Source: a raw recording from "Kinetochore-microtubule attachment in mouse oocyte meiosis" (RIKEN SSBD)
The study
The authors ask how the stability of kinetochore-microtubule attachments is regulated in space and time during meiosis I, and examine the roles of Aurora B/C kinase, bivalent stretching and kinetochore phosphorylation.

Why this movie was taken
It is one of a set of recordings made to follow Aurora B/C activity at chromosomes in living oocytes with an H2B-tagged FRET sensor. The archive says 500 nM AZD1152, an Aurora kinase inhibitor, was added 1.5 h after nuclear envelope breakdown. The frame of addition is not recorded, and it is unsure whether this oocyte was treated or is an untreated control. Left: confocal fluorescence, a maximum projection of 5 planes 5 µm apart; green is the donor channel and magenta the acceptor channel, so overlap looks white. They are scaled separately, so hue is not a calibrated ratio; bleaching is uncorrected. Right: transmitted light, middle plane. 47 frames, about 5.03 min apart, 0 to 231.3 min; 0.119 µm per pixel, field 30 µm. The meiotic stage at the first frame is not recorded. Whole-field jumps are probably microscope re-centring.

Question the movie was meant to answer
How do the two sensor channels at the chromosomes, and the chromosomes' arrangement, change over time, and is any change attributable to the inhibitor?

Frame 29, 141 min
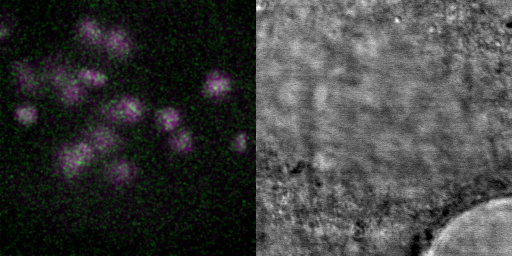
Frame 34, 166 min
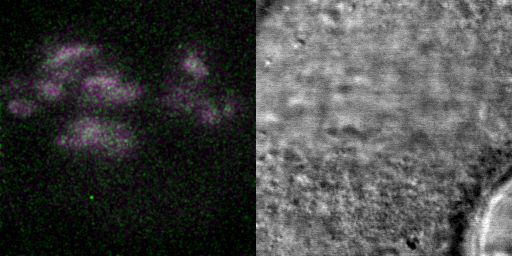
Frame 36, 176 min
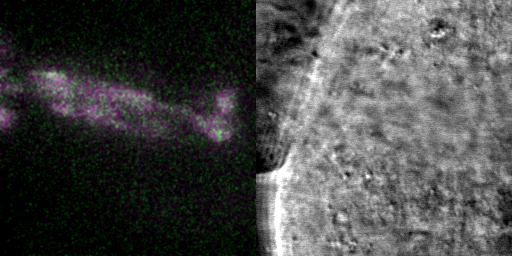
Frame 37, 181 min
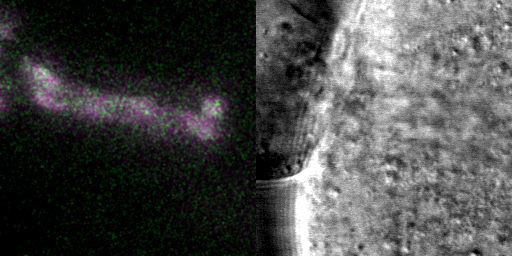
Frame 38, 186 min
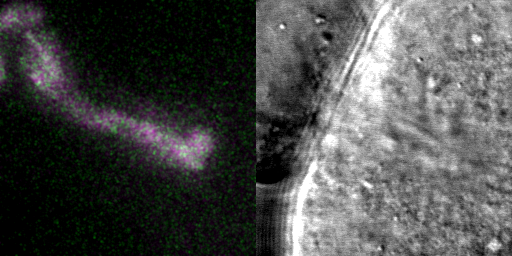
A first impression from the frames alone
Anaphase-like separation starts from dispersed bivalents, suggesting a weak or bypassed checkpoint. Seen: masses are still scattered at 141-161 min, yet the chromatin is drawn out at 166-176 min and later divides into two sets. Known: unattached kinetochores normally delay anaphase, although the mouse oocyte checkpoint tolerates some misalignment, and Aurora inhibition can weaken it. Inference: the checkpoint was satisfied or bypassed with many bivalents off the equator. Treatment and starting stage are unrecorded, so the cause is open.

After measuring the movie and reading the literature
Egg chromosomes separate before they line up
In one mouse egg clearly, and in two of three others in weaker form, chromosomes began to separate while some still lay away from the middle of the spindle, which resembles what is already published for eggs lacking Aurora B/C enzyme activity, although whether these eggs received the inhibitor is not recorded.

The decisive tests of a weak checkpoint - Mad2, securin or cyclin B, a treatment record, an untreated control - cannot be run here. Only chromosome position was tested.

In oocyte L11 the paired chromosomes form a partial plate at 50-60 min, lose it, and never fully re-form one. At 141-161 min chromatin spans 17-22 µm along the axis of the coming separation, and no in-plane direction reduces the spread below 12.6 µm. The same measurement gives 9.2 µm for L11's best transient plate and 7.2 µm for the plate in L22. At 166-176 min masses are drawn out along that axis, and two similar masses follow. The observation holds, but not for 'all' chromatin: 61-74% lies in one 8-µm slab, and by that fraction frame 33 is no worse than the loose plate of frames 12-13. An end-on plate is unlikely, because the spread is in the image plane and the arrangement turns little from frame to frame. Maximum projection cannot create such spread, though it hides depth.

Across the set the claim is strong in 1 of 4 oocytes, weaker in 2 (L20, L26, where a contracted main group has outlying masses) and not shown in 1 (L22, which compacts first). All four contract before separating, which counts against a wholly scattered start.

Aurora B/C inhibition is the most likely cause, at about 65%, by inference. PMC3937256, the nearest paper opened, describes misalignment, homologue separation despite it, and polar bodies that extrude then retract when both kinases are blocked, and equates this with AZD1152. L20 fits: its polar body goes out of view and the chromatin sets come together, although the field re-centred. In L11 acceptor rises as donor falls over the first 45 min with steady background, but 3 of 4 oocytes show no such shift and the sensor is uncalibrated. Aurora inhibition removes Mad1 from oocyte kinetochores within 5 min (PMC5665484), so a weakened checkpoint is plausible; one wrongly satisfied by attachments that cannot be released fits equally. Acceleration cannot be judged without the time of envelope breakdown. Normal tolerance of a few misaligned bivalents (about 20%) and light or sensor toxicity remain open.

The source paper was readable only as an abstract, which does not report this. The phenotype is already published. What remains is a 5-min description of one oocyte, of low interest.

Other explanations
(1) Checkpoint satisfied by wrong but stable attachments rather than weakened: not separable here; about 45% as part of the mechanism, overlapping the main explanation. (2) End-on plate: L11 about 5%. Frame-to-frame arrangement at 32-36 shows no large turn (best registration within 10 degrees, correlation 0.79 for 32-33 and 33-34, 0.68 for 34-35; 0.42-0.54 for unrelated pairs), and the spread is along the in-plane axis. L22: plausible, ring at frames 31-37 becoming a plate at 39, though consecutive frames also register within 10 degrees, so a turn about an in-plane axis or true congression remain open. L20: not excluded. (3) Untreated oocytes with normal tolerance of a few misaligned bivalents: about 20%; raised because L20 and L26 contract to a main group with outliers. (4) Phototoxicity or sensor over-expression: about 10-15%, not excluded. (5) Projection alone: cannot create in-plane spread, but hides depth and may omit chromatin outside the five planes.

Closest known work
Nearest opened: PMC3937256. Dominant-negative AURKC, blocking AURKB and AURKC, gives misaligned chromosomes, univalents (suggesting active APC/C), lost BUB1 and polar bodies that extrude then retract; the authors equate this with ZM447439/AZD1152. With AURKC alone blocked, chromosomes oscillate between nearly aligned and misaligned, resembling L11 at 50-75 min. Same: misalignment and homologue separation despite it. Differs: mutant, no FRET sensor, L11's timing. Nothing of substance is left as new beyond one oocyte's 5-min description. Also opened: PMC5665484, ZM447439 reverses Mad1 on kinetochores within 5 min, after DNA damage; PMC12056248, cites premature anaphase I with non-phosphorylatable HEC1; PMC3220673, few univalents hold the checkpoint, so against easy escape; PMC11442388, AZD1152 misaligns chromosomes in meiosis II; PMC7363986, cites the source. Not opened: PMC3898714 (abstract, a check, first division unaffected by rare misaligned bivalents); Lane et al. 2010 (title in a check, ZM447439 accelerates first meiosis by overriding the checkpoint).

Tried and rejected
End-on plate in L11: rejected by in-plane extent, any-angle search and registration. Threshold and axis choice: do not change L11's extent materially. The 8-µm slab fraction as a sole plate test: rejected, since it overlaps between frames 12-13 and 33. Repeated frames and saturation: none relevant. Field-wide change behind the ratio rise: background steady. Comparing absolute ratios between movies: not valid, scaled separately. Unequal segregation (L26 4.5-5.9:1; L20 1.4-2.3:1 at frames 39-43; L11 about 1:1): not claimed, because projection and out-of-range chromatin affect it. Polar body retraction in L11: bulge at frames 42-45, flat by 47, but re-centring makes it uncertain.

